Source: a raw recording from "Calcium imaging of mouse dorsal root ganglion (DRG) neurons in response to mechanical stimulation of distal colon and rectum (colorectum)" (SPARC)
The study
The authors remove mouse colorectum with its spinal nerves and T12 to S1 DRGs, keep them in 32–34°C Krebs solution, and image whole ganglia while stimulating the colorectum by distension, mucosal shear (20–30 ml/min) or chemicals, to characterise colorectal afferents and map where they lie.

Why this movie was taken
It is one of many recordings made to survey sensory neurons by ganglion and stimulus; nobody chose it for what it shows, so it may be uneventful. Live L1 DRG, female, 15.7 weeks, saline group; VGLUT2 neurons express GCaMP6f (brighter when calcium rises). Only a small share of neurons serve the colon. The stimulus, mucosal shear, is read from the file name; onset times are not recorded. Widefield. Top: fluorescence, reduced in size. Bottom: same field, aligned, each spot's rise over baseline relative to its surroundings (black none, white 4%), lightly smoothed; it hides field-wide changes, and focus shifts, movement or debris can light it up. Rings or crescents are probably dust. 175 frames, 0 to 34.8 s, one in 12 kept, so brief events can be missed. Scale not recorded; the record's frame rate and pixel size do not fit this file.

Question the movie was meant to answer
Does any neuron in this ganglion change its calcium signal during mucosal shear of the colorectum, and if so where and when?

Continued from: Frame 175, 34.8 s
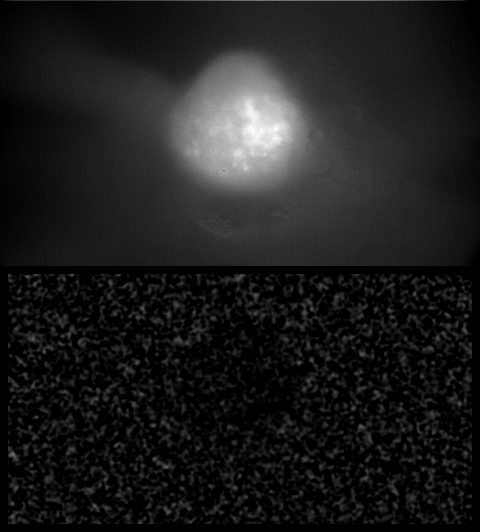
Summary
The L1 ganglion houses sensory cell bodies whose peripheral axons reach many tissues, including, for a small minority, the colorectum. Mucosal shear should depolarise sensitive endings; if spikes invade the cell body, calcium enters and GCaMP6f brightens that VGLUT2 neuron. In DRG neurons one spike usually adds more than 3%, and the signal returns to baseline in 1–2 s (PMC6513768). In this movie, the in-focus neurons keep nearly the same brightness pattern from 0 to 34.8 s and none shows such a rise. The whole ganglion and its nerve dim together by about 2.6%, probably from bleaching.

The upper dome changes by about 1%, brightening beneath the tip notably at 0–1.8, 3.4–4.4, 5.4–5.6, 8.2–8.6, 14.0–14.6, 17.6–18.4, 22.0–22.2, 27.8–28.2 and 34.6 s. It reverses, with the nerve-facing side brighter, at 11.0–12.6, 17.2, 19.4–19.6, 23.6–24.0, 25.2, 27.2–27.4 and 30.0 s. A spot on the far lower flank tends to light up with the reversals. The sharp cell bodies show no matching changes, so a blurred structure moving in or above the dome is likelier than firing or rocking of the whole ganglion. Separately, the field jolts at 5.2 s and shifts at 27.2 s.

One cell-sized spot on the nerve-facing part of the cluster rises weakly at 21.2–21.4, 27.0–28.2, 29.0–29.2 and 29.6–30.0 s, by at most about 1.4%, and is lost by 30.4–30.6 s. It could be weak firing or a local focus change.

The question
The movie answers only partly: no neuron shows a confirmed calcium response, and none can be tied to shear. The in-focus cell bodies show no lasting rise, as at 13.4, 21.0 and 34.8 s. The one candidate, on the nerve-facing part of the cluster, is best seen at 27.6–27.8 s and again at 29.8 s. It stays in place while the dome pair reverses, which favours a neuron, but its rise is small and slow and begins around a shift of the preparation, which favours focus. The same spot also brightens weakly in a probable distension recording of this ganglion, near 8.0–9.6 and 22 s, so nothing makes it specific to shear. Because DRG signals take 1–2 s to decay, an ordinary in-focus response should not have fallen between sampled frames. Weak, deep or out-of-focus responses, and other focal planes, are not excluded, and shear onset is unknown. Few shear responders would be expected here anyway: mucosal afferents are about 4% of mechanosensitive splanchnic colonic afferents and give only brief bursts, while muscular-mucosal afferents occur only in the pelvic pathway (PMC6288476).

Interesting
1. The candidate spot rises repeatedly at one fixed place, in two recordings, without spike-like onsets. This could mean low-rate firing in an out-of-focus neuron, probably spontaneous, or a local focus effect. Confidence is low. The full-rate recording, refocused on that cell, should show fast rises and slower decays if it fires; repeated shear trials with logged onset would test the link.

2. The dome pair and flank spot light up in the same three places in the distension recording, so they are not specific to shear. A loose strand of tissue swinging in the bath is one guess. I am fairly confident they are not calcium, but not of their cause. The field also jitters very slightly, about every 0.84 s as sampled, in both recordings of this ganglion, and debris moves with it; a pump or table vibration is plausible. Stopping the perfusion, focusing above the dome and recording colorectal pressure would separate these.

3. Distinct cell bodies are visible in the cluster but not in the upper dome. The dome could be richer in axons, or simply out of focus; focus is likelier. Confidence is low. A focus series, then clearing and staining for neuronal cell bodies and axons, would decide.

